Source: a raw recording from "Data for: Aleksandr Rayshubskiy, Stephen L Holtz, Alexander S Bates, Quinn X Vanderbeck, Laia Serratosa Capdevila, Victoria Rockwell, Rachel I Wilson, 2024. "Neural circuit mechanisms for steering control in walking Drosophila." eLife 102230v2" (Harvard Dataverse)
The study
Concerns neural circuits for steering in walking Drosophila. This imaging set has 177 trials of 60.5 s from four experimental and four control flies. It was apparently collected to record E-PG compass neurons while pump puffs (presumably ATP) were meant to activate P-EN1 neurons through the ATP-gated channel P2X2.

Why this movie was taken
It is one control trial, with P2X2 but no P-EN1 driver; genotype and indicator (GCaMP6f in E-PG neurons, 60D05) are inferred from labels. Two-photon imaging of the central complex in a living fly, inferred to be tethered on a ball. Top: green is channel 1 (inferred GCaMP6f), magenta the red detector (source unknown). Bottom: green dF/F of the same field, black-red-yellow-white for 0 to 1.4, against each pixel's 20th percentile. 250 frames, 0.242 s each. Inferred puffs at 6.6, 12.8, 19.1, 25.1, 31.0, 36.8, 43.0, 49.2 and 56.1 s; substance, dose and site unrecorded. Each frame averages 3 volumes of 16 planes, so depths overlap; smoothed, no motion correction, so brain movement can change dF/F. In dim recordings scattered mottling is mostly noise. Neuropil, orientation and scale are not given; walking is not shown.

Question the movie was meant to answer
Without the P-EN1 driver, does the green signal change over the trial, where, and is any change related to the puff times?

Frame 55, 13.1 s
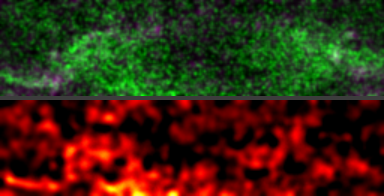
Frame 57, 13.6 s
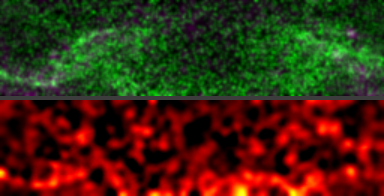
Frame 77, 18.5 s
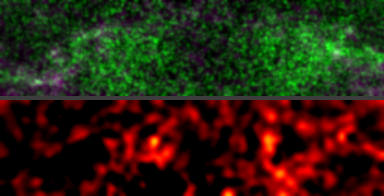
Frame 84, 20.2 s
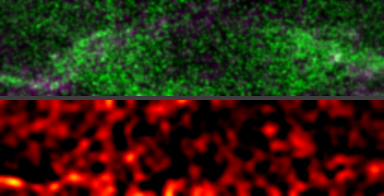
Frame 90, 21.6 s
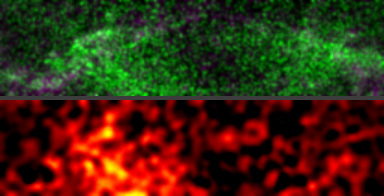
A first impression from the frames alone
Strand brightens when the lobe is quiet, so it may report a bump hidden below the field. Seen: the strand is bright at 20.2, 31.8, 37.2 and 50.1 s, when activity sits at the border or midline, and weak at 21.6, 46.7 and 58.1 s, when the lobe body is strongest. At 32.8 and 42.8 s it stays bright although little else in the field is active. The notes found little accompanying red change. Inference: the strand probably carries processes of E-PG cells whose wedges lie mostly below the cropped edge. Some apparent fading of the bump could then be travel out of view. This goes beyond the notes' pairing of strand with midline, because the strand can be active almost alone.

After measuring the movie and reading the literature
Side fibre mirrors clipped part of compass ring
A thin fibre beside one fly's compass ring brightens when activity reaches the ring sector cut by the bottom edge of the picture (all 11 of its peaks in this movie), so it mostly follows a partly visible sector and does not clearly act alone.

Two tests could not be run: imaging fly04's whole ring, and tracing single cells. So the fibre's identity and any activity beyond the frame remain untested.

Compass neurons (E-PG cells) each cover a wedge of the ellipsoid body and send axons to the protocerebral bridge and gall. A fibre leaving the ring should therefore brighten when the activity bump sits on its wedges. The first reader saw such a fibre on the left, dim when the lobe was brightest, and proposed that it reports a bump below the cropped frame, since it could glow 'almost alone'.

The fibre signal is real. Its two halves agree at r=0.89, local red explains under 3% of it, and its main relation survives removal of brain motion (partial r 0.82). The contrast with the lobe is loose: the fibre is low at three of five lobe peaks and high at two.

What it follows is the bottom midline, a ring sector clipped by the frame edge: r=0.84. Midline activity is above median within one frame of all 11 fibre peaks, against 6.6 expected by chance. Two of 11 midline peaks have little fibre response. So 'active almost alone' is not confirmed. Yet after midline, border, lobe, flank and motion are removed, the fibre's halves still agree (r=0.46, null limit 0.18), chiefly around 50 and 33 s. Some signal may come from wedges beyond the edge; residual axial motion or slow decay could also contribute.

Other movies give partial support. Left fibre and lower midline match in flies 17 (r=0.91) and 22 (r=0.58), making three of five flies; in fly02 the upper left fibre follows the left lobe instead, and fly03 is too dim. When I hid the lower field, the fibre alone predicted that sector in the main movie (cross-validated R2 0.69) where the visible ring could not (-0.03); combining both gave 0.57. In flies 17 and 22 the fibre added to the visible ring. A fibre can therefore warn that a bump has moved rather than faded. The source study discards trials with fading bumps, but I do not claim its result is affected.

Depth averaging means that 'sector' is a projected position, not an identified wedge. It cannot easily produce a sharp fibre matched to a patch 150 px away.

The source paper analyses ring sectors and, in passages read, does not mention fibres. The nearest known work, the central-complex connectome, predicts wedge-specific gall axons, with 90-degree spacing in each compartment. One broad peak suggests a sub-bundle or uneven labelling; that is inference. I rate this a modest functional illustration of known wiring.

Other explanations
1. Movement. Motion terms explain 25-30% of the strand, but partial strand-midline r given motion is 0.82, and motion predicts the lower sector with cross-validated R2 of only 0.14. As main cause 5%; rigid in-plane correction cannot exclude a small axial share.
2. Bleed-through from red or autofluorescence. The inner strand overlaps a red band, but red explains 2.7% and the outer strand behaves the same. 2%.
3. Projection, averaging or scatter. Each frame averages 3 volumes of 16 planes, so a strand and a sector may lie at different depths, and light above or below the strand can enter its pixels: raw flank correlates 0.62 with the strand. This cannot easily yield a sharp line matched to a patch about 150 px away with a negative lobe between, and flank-subtracted r is 0.87. 3% as main cause. Overlapping depths do make 'sector' a projected position, not an identified wedge.
4. Another 60D05-labelled cell type with co-varying activity. Not excluded; 20%.
5. Strand-excess frames are noise or slow decay. A 1-frame decay raises R2 from 0.75 to 0.78, but residual agreement between halves persists (0.46 against 0.18). 35%.
6. Puff response. Strand change 0.109, p=0.12; midline 0.149, p=0.016, uncorrected among three tests. Midline puff effect not excluded.

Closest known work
Nearest: PMC9477501 (Hulse 2021; passages opened). All E-PG neurons arborise in the gall, in a dorsal or ventral compartment by wedge, with a motif at 90-degree increments. Same: predicts that fibres outside the ring belong to particular wedges. Differs: anatomy only; and a complete dorsal or ventral bundle should draw on wedges spaced round the ring, whereas this strand has one broad peak. Left as new: a functional example in a living fly, in 11 of 11 peaks of one movie.
PMC5440168 (Turner-Evans 2017; passages opened): E-PG cells have spiny ring arbors and boutons in bridge and gall; one bump moves round the ring; 60D05 labels E-PG; E-PGs were imaged in the gall of a dissected brain under P-EN activation. Heading tuning of a lateral fibre was not in the passages read.
PMC6283239 (Wolff & Rubin 2018; passages opened): catalogues E-PG as PB_G1-8.b-EBw.s-D/V GA.b; morphology.
PMC12279373 (source; opened): same preparation, ring sectors only.

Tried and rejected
Strand as inverse of the lobe: rejected, r=-0.31 and the strand is high at 2 of 5 lobe peaks. Red or motion as main cause: rejected. Strand alone: a first threshold found 7 of 76 strand-bright frames with low midline, border and lobe, but no strand peak lacks above-median midline activity within 1 frame. My own earlier 3-frame coincidence count is weak (8.8 of 11 expected by chance, p=0.068), so I rely on the 0- and 1-frame counts. Edge padding or motion correction creating the match: rejected, r=0.83 in both checks. Adding the whole ring area barely beat the midline alone (cross-validated R2 0.73 against 0.72). Puff locking of the strand: p=0.12. Fly02 trial 5's lower left strand barely passes the null (0.36 against 0.32). Literature searches for gall or axon imaging of heading tuning found nothing closer; coverage is limited to open access.

